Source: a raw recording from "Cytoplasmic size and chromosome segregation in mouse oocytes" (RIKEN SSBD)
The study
The authors artificially halve or double the cytoplasm of mouse oocytes, film them alongside controls, and ask whether cytoplasmic volume affects the acentrosomal spindle and chromosome segregation in meiosis I.

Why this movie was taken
It is one of many live recordings made to compare oocytes of different cytoplasmic size. The file name points to Figure 1C, but whether this oocyte was halved, doubled or a control was not recorded. It was not chosen for its content and may be uneventful. Left panel: confocal fluorescence, a maximum projection of 11 planes 4 µm apart; green (EGFP channel) is probably spindle microtubules and magenta (mCherry channel) probably chromosomes, both inferred because the archive names no markers. Right panel: transmitted light, middle plane only. There are 199 frames about 4.87 min apart, 0 to 963.8 min; the meiotic stage at time 0 is not recorded. Each panel is 53 µm wide (0.119 µm per pixel), so a cell may not fit in view. Whole-field jumps are probably the microscope re-centring. Images are smoothed, with fixed contrast per channel and bleaching uncorrected; 24 frames are missing and black.

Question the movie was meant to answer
How do the presumed spindle and chromosome signals change in shape, arrangement and position over the recording, when, and does the oocyte divide?

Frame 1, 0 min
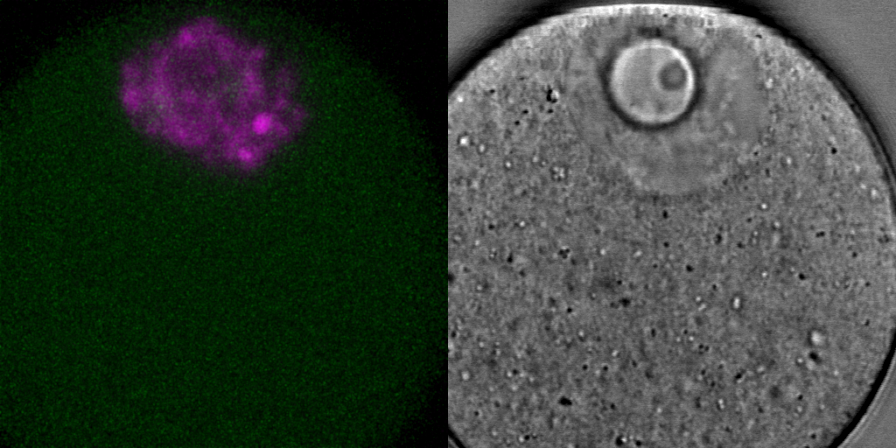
This mouse oocyte is still in prophase I arrest, or only just released from it. Its large nucleus, the germinal vesicle, is intact: transmitted light shows a smooth-edged, roughly 24 µm nucleus enclosing one prominent nucleolus with a small vacuole-like inclusion. The presumed chromosome marker is confined to this nucleus as diffuse, patchy chromatin, denser around the nucleolus. Its brightest spots are probably clustered pericentromeric heterochromatin. The presumed microtubule marker is dim and diffuse through the cytoplasm, with no spindle, as expected before nuclear breakdown.

In mouse oocytes generally, Cdk1 activation dissolves the nuclear envelope and condenses the paired chromosomes. Lacking centrioles, the cell builds its spindle from many microtubule-organizing centres plus chromatin-driven nucleation. The barrel-shaped spindle then aligns the bivalents and moves to the cortex along actin, where homologues separate and one set leaves in a small polar body.

The experiment asks whether cytoplasmic volume alters this, perhaps by setting the supply of spindle components or diluting nuclear factors and checkpoint signals. The nucleus already lies close to the cortex, which could shorten later migration. The visible curvature suggests a cell about 60 µm across, small for a full-sized mouse oocyte and compatible with halving, but one plane cannot establish that.

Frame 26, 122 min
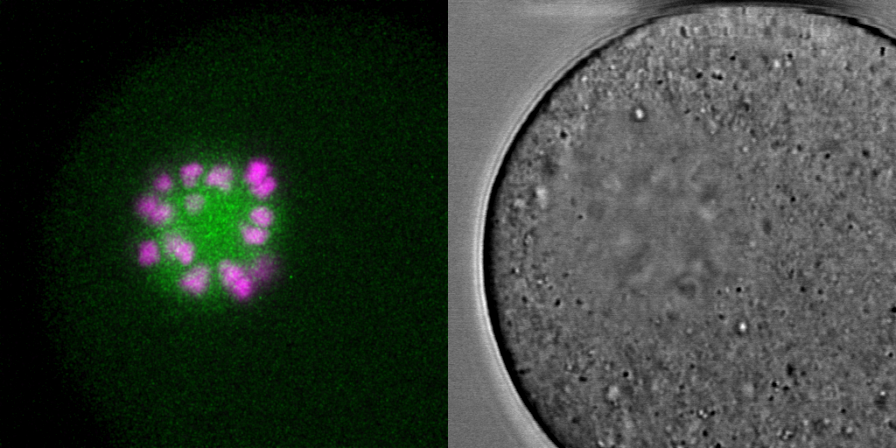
The oocyte has re-entered meiosis and is now in prometaphase I. Its germinal vesicle and nucleolus are intact at 15 min and gone by 24 min, when the chromatin is already condensing into clumps and short threads, as expected once Cdk1 dismantles the nuclear lamina. Until 39 min only a faint patch of the presumed microtubule marker lies beside the chromosomes. By 49 min it gathers between them and projects outward in short tongues, so most assembly follows nuclear breakdown by about half an hour, probably through microtubule-organizing centres and chromatin-driven nucleation. The cell is briefly drawn into a blunt cone over the breakdown site at 24 to 29 min and is rounded again by 39 min; the cause is not visible.

By 102 min the microtubules form a compact mass with most bivalents pushed to its edge, and by 122 min these make a clearer ring about 17 µm across. This resembles the prometaphase belt known from mouse oocytes, which exposes kinetochores to microtubules before biorientation. The nearly chromosome-free centre suggests a belt viewed along the spindle axis, though no poles are resolved. It is not yet an aligned metaphase plate.

The assembly lies roughly 18 µm from the nearest visible cortex, deeper than the nucleus did, suggesting inward movement, although cell rotation could contribute.

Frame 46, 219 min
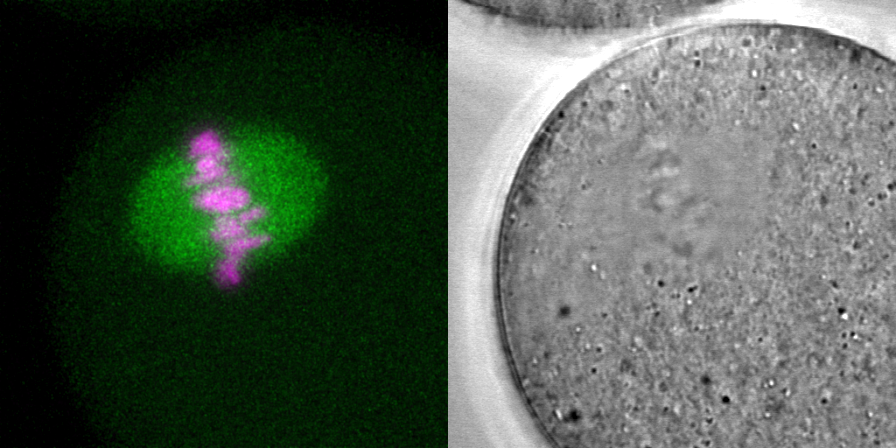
The oocyte has turned its prometaphase belt into a bipolar spindle with a metaphase-like plate. Microtubules first bulge beyond the bivalent ring at 136 min, and by 156 min they form an elongated spindle while the bivalents remain spread out. The bivalents gather near the equator by 170 min and form a band across it by 185 min, with the outlier at the spindle edge in line by 204 min. Elongation therefore precedes congression, although part of the switch from ring to band is probably the belt tilting from nearly face-on to edge-on, which supports the earlier reading.

At 219 min the broad-poled spindle is about 24 by 17 µm. Several bivalents are stretched along its axis, suggesting tension from opposing poles. In mouse oocytes kinetochore attachments mature over hours, so alignment need not mean stable biorientation, and homologues have not separated. The spindle centre still lies roughly 18 µm from the nearest visible cortex, so there is no clear migration yet.

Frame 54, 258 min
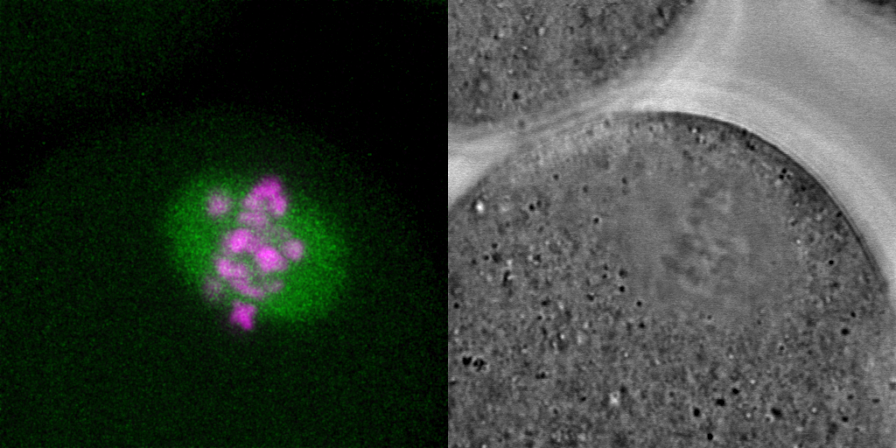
The oocyte stays in metaphase I or late prometaphase I, and its spindle remains bipolar and roughly the same size. The spindle shifts around the cell: relative to the neighbouring oocyte and the cell outline, it swings clockwise from one flank of the cell to the other, while its axis turns the same way. Turning together suggests that the whole oocyte is rolling rather than the spindle travelling alone. No zona pellucida is visible around it to hold it in place.

The bivalent band widens from 234 min, and by 258 min the bivalents appear as separate clumps with gaps between them. A plate tilting away from edge-on would do this. Real scatter is also possible, since kinetochores still correcting attachments can let bivalents slip from the equator. Two separating chromosome sets do not appear, so this is not anaphase.

The spindle centre now lies about 15 µm from the nearest visible cortex, against 18 µm earlier. This may be the start of migration, but rolling could produce it, and neither pole clearly leads toward that cortex.

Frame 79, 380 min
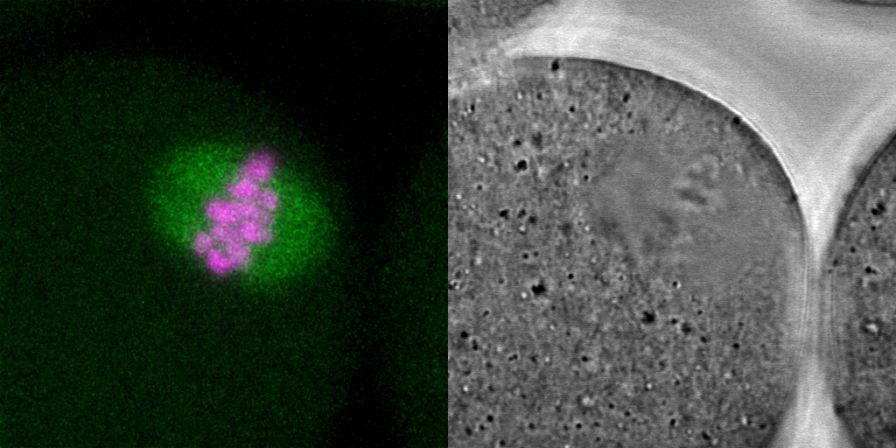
The oocyte stays in metaphase I, and its spindle is probably now migrating. The spindle centre lies about 12 µm from the nearest visible cortex, against 15 µm at 258 min, with most of the approach after 330 min, and one pole now clearly leads. Both poles end about 7 to 10 µm short of the cortex at 297 to 360 min; by 380 min the leading one is only about 3 µm short, where the granule-poor spindle zone nearly reaches the cell edge. Part of that last step could be rolling or a focus change, because the spindle axis turns as it happens. In mouse oocytes actin moves the spindle pole-first, placing one chromosome set where the polar body will form; actin is not labelled here.

The scattered bivalents return to a compact equatorial band by 297 min, then broaden with outliers at 360 min. Tilt or continuing attachment correction could explain this. Rods lying along the spindle axis in transmitted light suggest bivalents under tension. The spindle remains about 22 µm long with no homologue separation, so anaphase has not begun roughly 6 h after nuclear breakdown.

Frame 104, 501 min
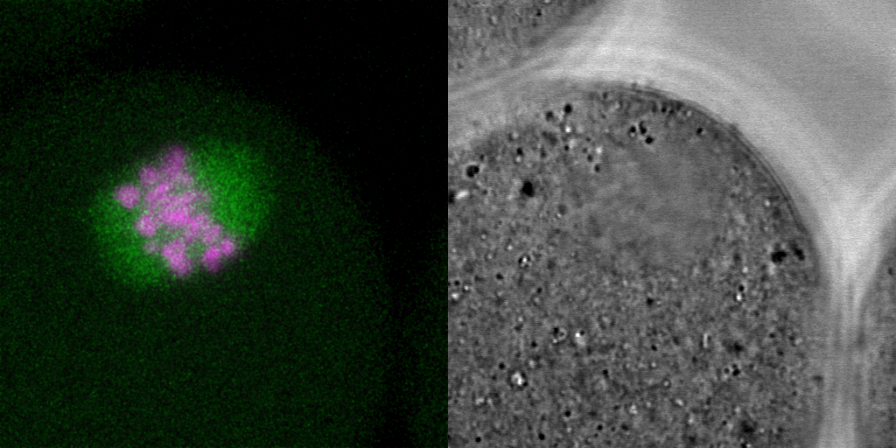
The oocyte stays in metaphase I, and its spindle turns without separating any homologues. At 419 min the bivalents form a side-on plate with rods along the spindle axis. By 438 min the spindle points nearly along the line of view, and about 20 separate compact bodies fill a disc roughly 15 µm across, matching the 20 bivalents of a mouse oocyte. Rods from the side but dots end-on suggest bivalents stretched between opposite poles. The occupied centre shows that the hollow prometaphase belt has become a filled plate.

By 462 min the spindle lies nearly side-on again. The broad, uneven band then and at 501 min could be residual tilt, imperfect alignment or both. Rolling of the oocyte or pivoting of the spindle could cause the turns.

The spindle keeps its peripheral position for about 100 min: its centre stays 10 to 12 µm from the nearest visible cortex from 385 to 482 min, which supports the migration I proposed at 380 min. By 501 min the centre lies about 15 µm and the leading pole about 6 µm from that cortex. This shift comes as the spindle axis turns and the cell edge goes out of focus, so rolling that carries the nearest cortex out of plane probably explains it better than a real retreat.

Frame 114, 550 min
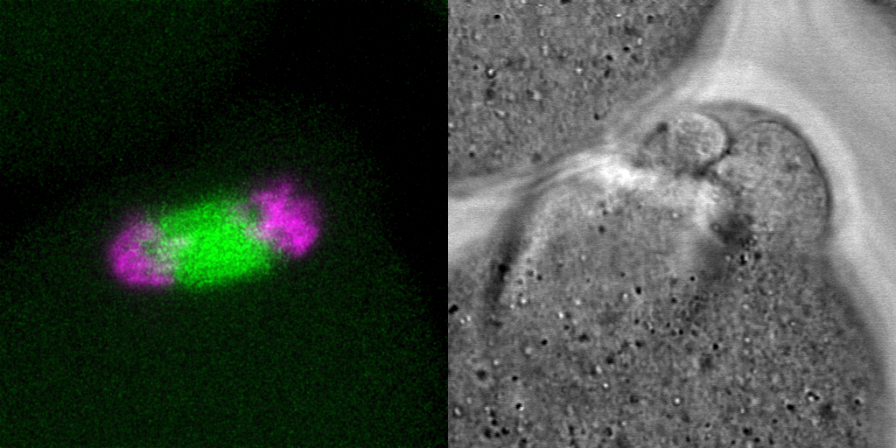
The oocyte enters anaphase I between 531 and 535 min, about 8.5 h after nuclear breakdown. Until then the bivalents stay in an uneven band; by 535 min two chromosome sets are about 10 µm apart, then about 14 µm at 540 min and 18 µm at 550 min. The speed and near-synchrony suggest APC/C activation, with separase cutting arm cohesin so that homologues part. A few trailing chromosomes appear to have joined their sets by 550 min. An uneven plate did not prevent anaphase, fitting the lenient checkpoint known in mouse oocytes.

The spindle moves outward as this happens: its centre lies about 15 to 16 µm from the nearest visible cortex at 526 min, 13 µm at 531 to 535 min and 10 µm at 550 min. In other work on mouse oocytes, falling Cdk1 activity triggers an actin-driven spindle migration after anaphase onset that pushes out the membrane [PMC6168559]; rolling could also contribute here. The spindle then narrows to roughly 9 to 10 µm, and the presumed microtubule marker concentrates between the sets, probably as bundled central-spindle microtubules that signal for cytokinesis.

The cortex bulges by 540 min and forms a small bleb and a larger lobe by 550 min, as spindle thrust and actomyosin contraction could produce. The outer set lies near the base of the larger lobe, the likely polar body, but its separation is not yet visible. The spindle starts anaphase with one pole leading and has turned more parallel to the nearby surface by 550 min.

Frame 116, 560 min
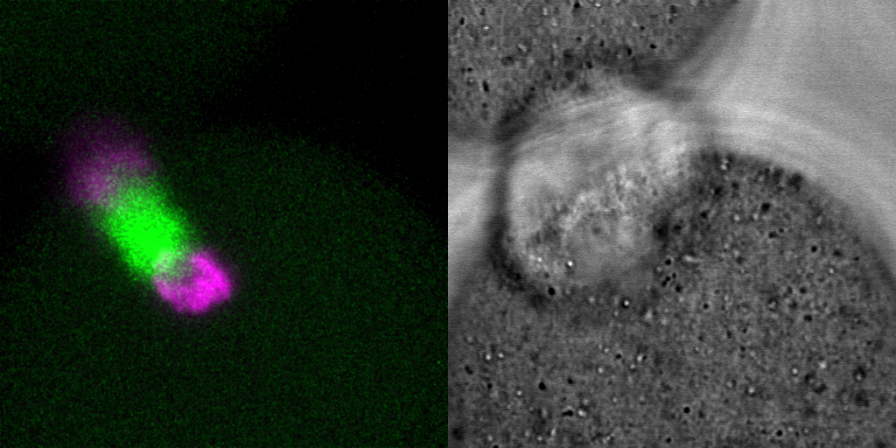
The oocyte is in late anaphase I, probably beginning telophase, and is setting up an asymmetric division. The spindle axis has turned by roughly 65° or more and now points steeply outward: one chromosome set lies in or beneath a pale, granule-poor bulge roughly 20 µm across, the other in the granular cytoplasm. A spindle turning perpendicular to the cortex as the furrow ingresses is well established for meiosis II in mouse oocytes [PMC8448345]; in meiosis I most spindles already stand perpendicular when anaphase starts [PMC6168559]. Whole-cell rolling may therefore account for much of this turn. The smallest rotation would put outward the set opposite the one I called outer at 550 min, so that assignment is uncertain.

The sets remain about 17 to 18 µm apart in projection, so fast separation has slowed, unless tilt hides more. The dim, blurred outer set probably lies out of focus rather than losing chromatin. The presumed microtubule marker brightens between the sets as the spindle narrows to about 8 µm, consistent with central-spindle bundling and perhaps furrow compression. No complete furrow or sealed polar body is visible yet.

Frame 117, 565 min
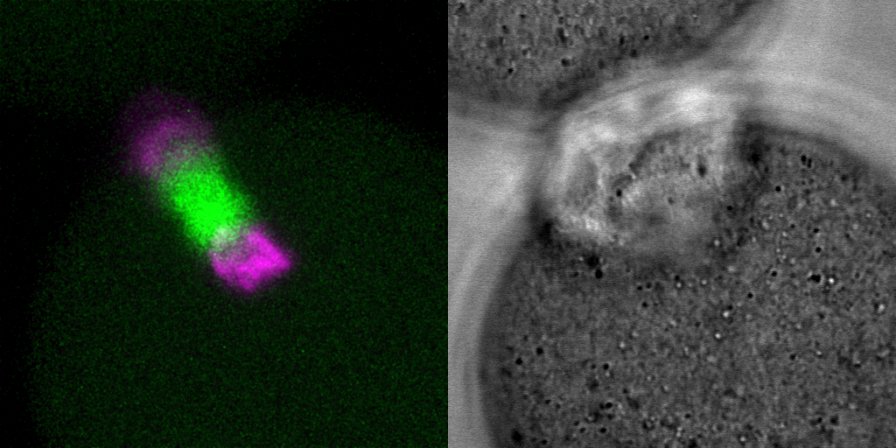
The oocyte holds its late-anaphase arrangement while the outer lobe is remodelled, with cytokinesis still incomplete. The chromosome sets remain about 18 µm apart and their axis turns by no more than a few degrees. The spindle and lobe shift together, so this is mostly re-centring. Fast separation and the large swing have therefore paused, at least in projection.

The presumed microtubule marker still fills a midzone roughly 8 µm wide, with no narrow waist or midbody. The central spindle has probably not yet been squeezed by a closing ring. The inner set keeps its cup shape, open toward the midzone, as if chromosomes were still grouped around a spindle end.

In transmitted light the lobe looks flatter and more folded, with a distinct notch on one shoulder. Actomyosin contraction could reshape it this way, but a small tilt or focus change could too. The outer set still overlies the lobe, supporting its assignment to the future polar body, and remains blurred, consistent with lying out of focus.

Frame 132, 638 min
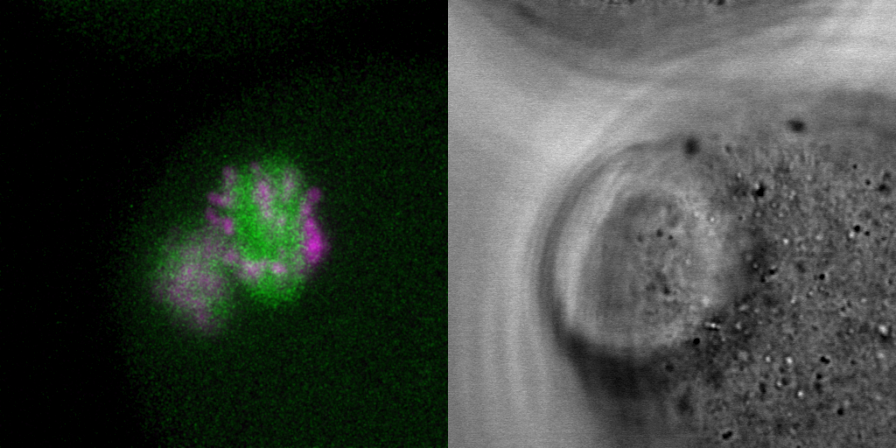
The oocyte has completed meiosis I chromosome separation, probably extruded its first polar body, and is entering meiosis II without re-forming a nucleus. From 574 to 604 min the presumed microtubule marker pinches down close to the inner chromosome set, leaving a neck about 3 µm wide at 613 min. A closing actomyosin ring bundling the midzone into a midbody would do this. The bright bridge has faded by 623 min, as the folded lobe becomes a smooth polar body about 22 by 17 µm; final membrane severing cannot be resolved.

The retained chromosomes open from a cup into a ring around new microtubules by 613 to 623 min and stay condensed as separate bodies. By 638 min the microtubule mass is about 18 by 11 µm, with chromosomes mostly at its edges, resembling early meiosis II spindle assembly. In mouse oocytes rapid Cdk1 reactivation prevents an interphase. The chromosomes are not yet aligned. The polar body's shift over the oocyte is probably rolling.

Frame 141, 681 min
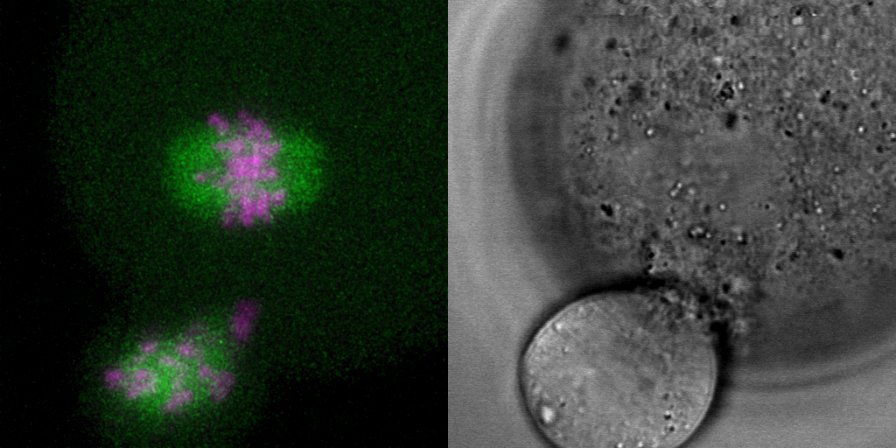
The oocyte is assembling its meiosis II spindle and has reached late prometaphase or early metaphase II. By 652 min the microtubule mass has become bipolar, with chromosome-poor ends. The chromosomes move off its edges into a broad band, which tightens by 681 min, although several still stray from the equator. This sequence suggests pole formation followed by congression, as sister kinetochores attach to opposite poles. The spindle, about 19 by 11 µm, is smaller than in meiosis I and lies roughly parallel to the surface beneath the polar body.

The polar body now sits beside the oocyte as a nearly round cell about 24 µm across. Its move, with the spindle axis turning the same way, suggests rolling, though the axis turns further, so some spindle pivoting is possible. Its chromosomes are now sharp, condensed and set among microtubules, supporting the earlier out-of-focus reading. One elongated body remains near the contact with the oocyte, perhaps a straggler left by the closing furrow. Membrane severing is still unresolved.

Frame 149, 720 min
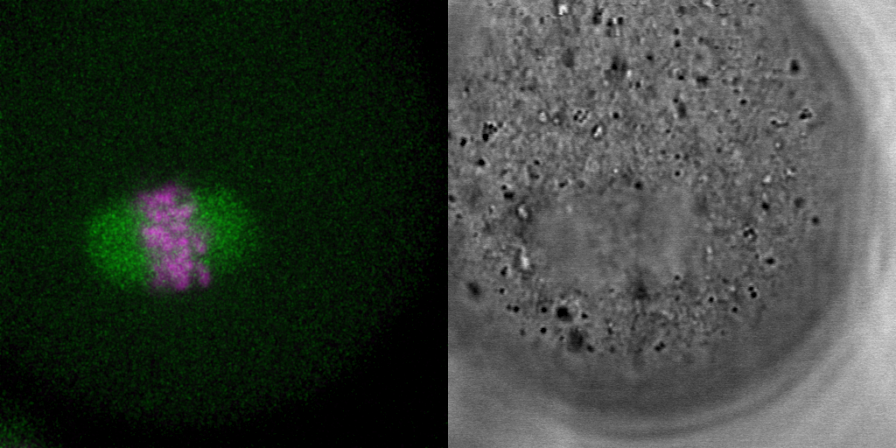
The oocyte has reached metaphase II or late prometaphase II: its chromosomes, still uneven at 681 min, now form a compact band across the spindle equator, but alignment is not steady. At 701 to 706 min several bodies stray toward one pole, at 716 min one extends toward the other, and at 720 min no clear outlier is visible. This probably reflects attachment correction and chromosome oscillation before sister kinetochores face opposite poles, although spindle tilt contributes to the apparent width. The spindle holds its size, about 20 by 12 µm, and the sisters do not separate. In unfertilized mouse oocytes Emi2 blocks APC/C and maintains this state.

The spindle now appears deep, its centre 20 to 23 µm from the nearest visible edge of the oocyte from 691 to 720 min, against about 19 µm at 681 min and 12 to 14 µm at 643 to 657 min. The polar body leaves view as the axis rocks, so rolling probably explains this: the spindle may still lie under cortex above or below it. In the polar body, the straggler shifts along with the other chromosomes by 696 min, weakening my suggestion that the furrow trapped it.

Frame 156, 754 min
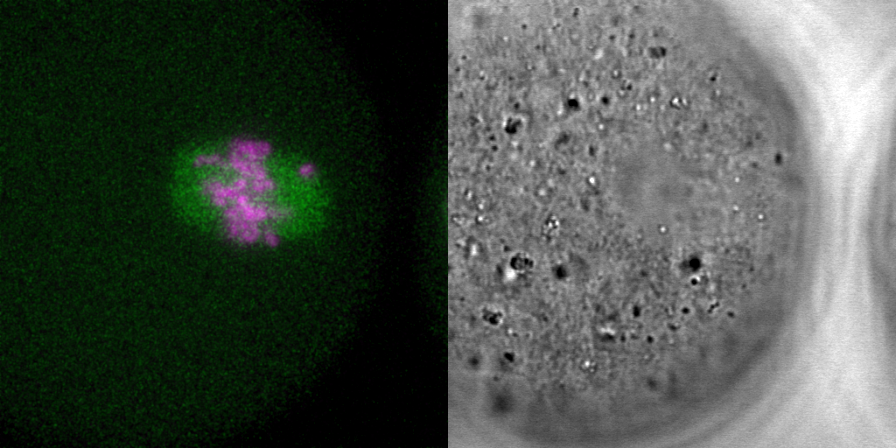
The oocyte remains in metaphase II arrest or late prometaphase II, and its alignment is still unstable. Within 5 min of the compact band at 720 min, one compact chromosome body lies off it toward one pole. Such an outlier is visible again at 730 and 745 min. By 754 min a body sits about 7 to 8 µm from the band centre at the spindle's flank, with another straying toward the opposite pole. These may be the same chromosomes, but some time points are missing. Kinetochores still correcting attachments would explain this; a prematurely separated sister chromatid is also possible but cannot be resolved. Tilt alone would not easily produce a detached body.

The spindle stays about 19 by 12 µm without anaphase, while its axis swings roughly 45° between 745 and 750 min. The granules also rearrange, so rolling probably contributes. The spindle centre is now about 15 µm from the nearest visible cortex, against 20 to 23 µm, but rolling prevents reading this as migration.

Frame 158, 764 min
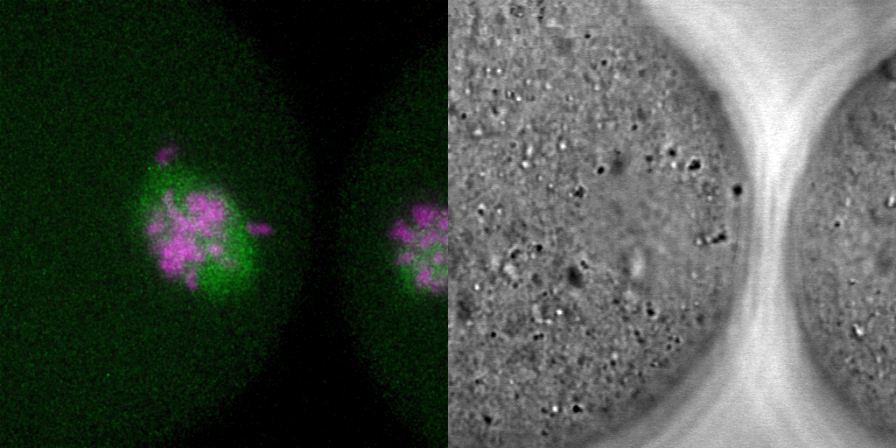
The oocyte remains in metaphase II arrest or late prometaphase II, and two chromosomes now lie clearly outside the main group. The spindle axis swings about 35° by 759 min, and the flank outlier turns with it. The body straying toward the other pole at 754 min appears farther out along that direction at 759 min, dim, then sharp just beyond the microtubules at 764 min. They are therefore probably the same two chromosomes, about 9 and 10 µm from the main group. Dyads attached mainly to one pole would behave this way; sister chromatids that parted early, one per side, are possible but unresolved.

The main group broadens into a loose, disc-like cluster about 10 µm across, probably through tilt plus some scatter, but does not split, so this is not anaphase. The shuffled granules suggest that rolling contributes to the turn. The chromosomes and microtubules newly in view across the gap belong to a neighbouring cell, probably the adjacent oocyte.

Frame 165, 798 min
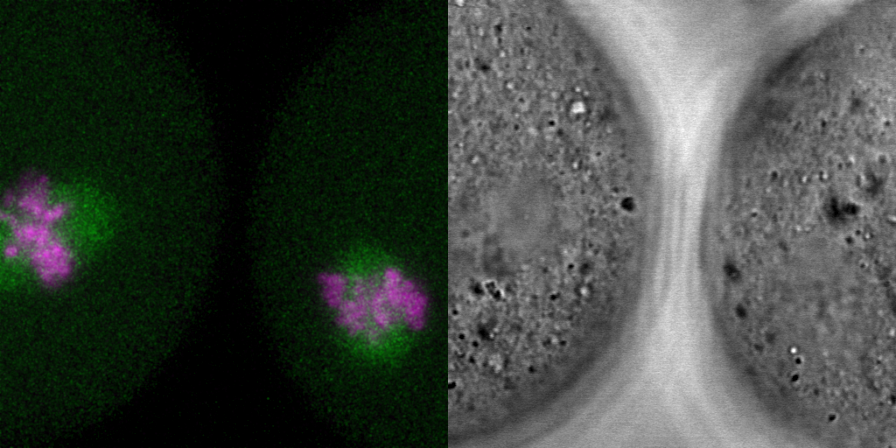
The oocyte stays in metaphase II arrest or late prometaphase II, and its spindle rolls through a nearly end-on view without separating its chromosomes. At 774 to 779 min the chromosomes form a rosette of separate, radially arranged bodies; by 789 to 793 min they again form an uneven band between two microtubule-rich poles. This supports tilt as the main cause of the broadening at 764 min.

The two outliers dim at 769 min. The one beyond the pole is not seen again, but the flank one persists for another 15 min and is sharp once more at 784 min, still about 8 µm from the centre of the group. At 789 min a rod projects from the rim of the band in the same place, joined to it, and by 793 min no clear outlier remains. The flank chromosome may therefore have rejoined the band through renewed kinetochore capture, but tilt could also hide either one.

The spindle lies about 21 µm from the cortex facing the neighbour, against 12 µm. Rolling, suggested by shuffled granules, could produce this without migration.

The neighbouring cell is clearly another large, granular oocyte. Its spindle also turns, showing a side-on plate at 793 min that broadens by 798 min, without anaphase; its meiotic stage is unknown.

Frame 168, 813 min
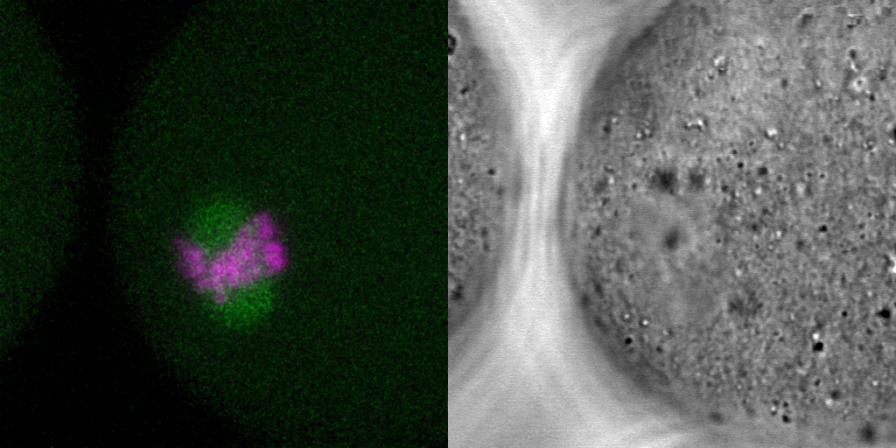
The recording's subject changes here: re-centring takes our oocyte's spindle out of view, so the neighbouring oocyte is now followed. At 803 min our oocyte shows only one microtubule-rich pole and a sliver of chromosomes; by 808 min only its edge remains. It was still unsplit when last fully visible at 798 min, so its later fate is unknown.

The neighbour keeps a short bipolar spindle, about 15 to 16 µm long, and does not enter anaphase. Its broad cluster at 798 min narrows to an equatorial band by 803 min, then spreads and bends toward one pole at 813 min as the axis tilts about 15°. Changing tilt probably explains much of this, with chromosomes still shifting along the spindle contributing. Its spindle stays about 13 to 15 µm from the cortex facing our oocyte, so there is no clear migration. Compact chromosomes fit metaphase or late prometaphase, but without its history or a visible polar body, meiosis I and II cannot be distinguished.

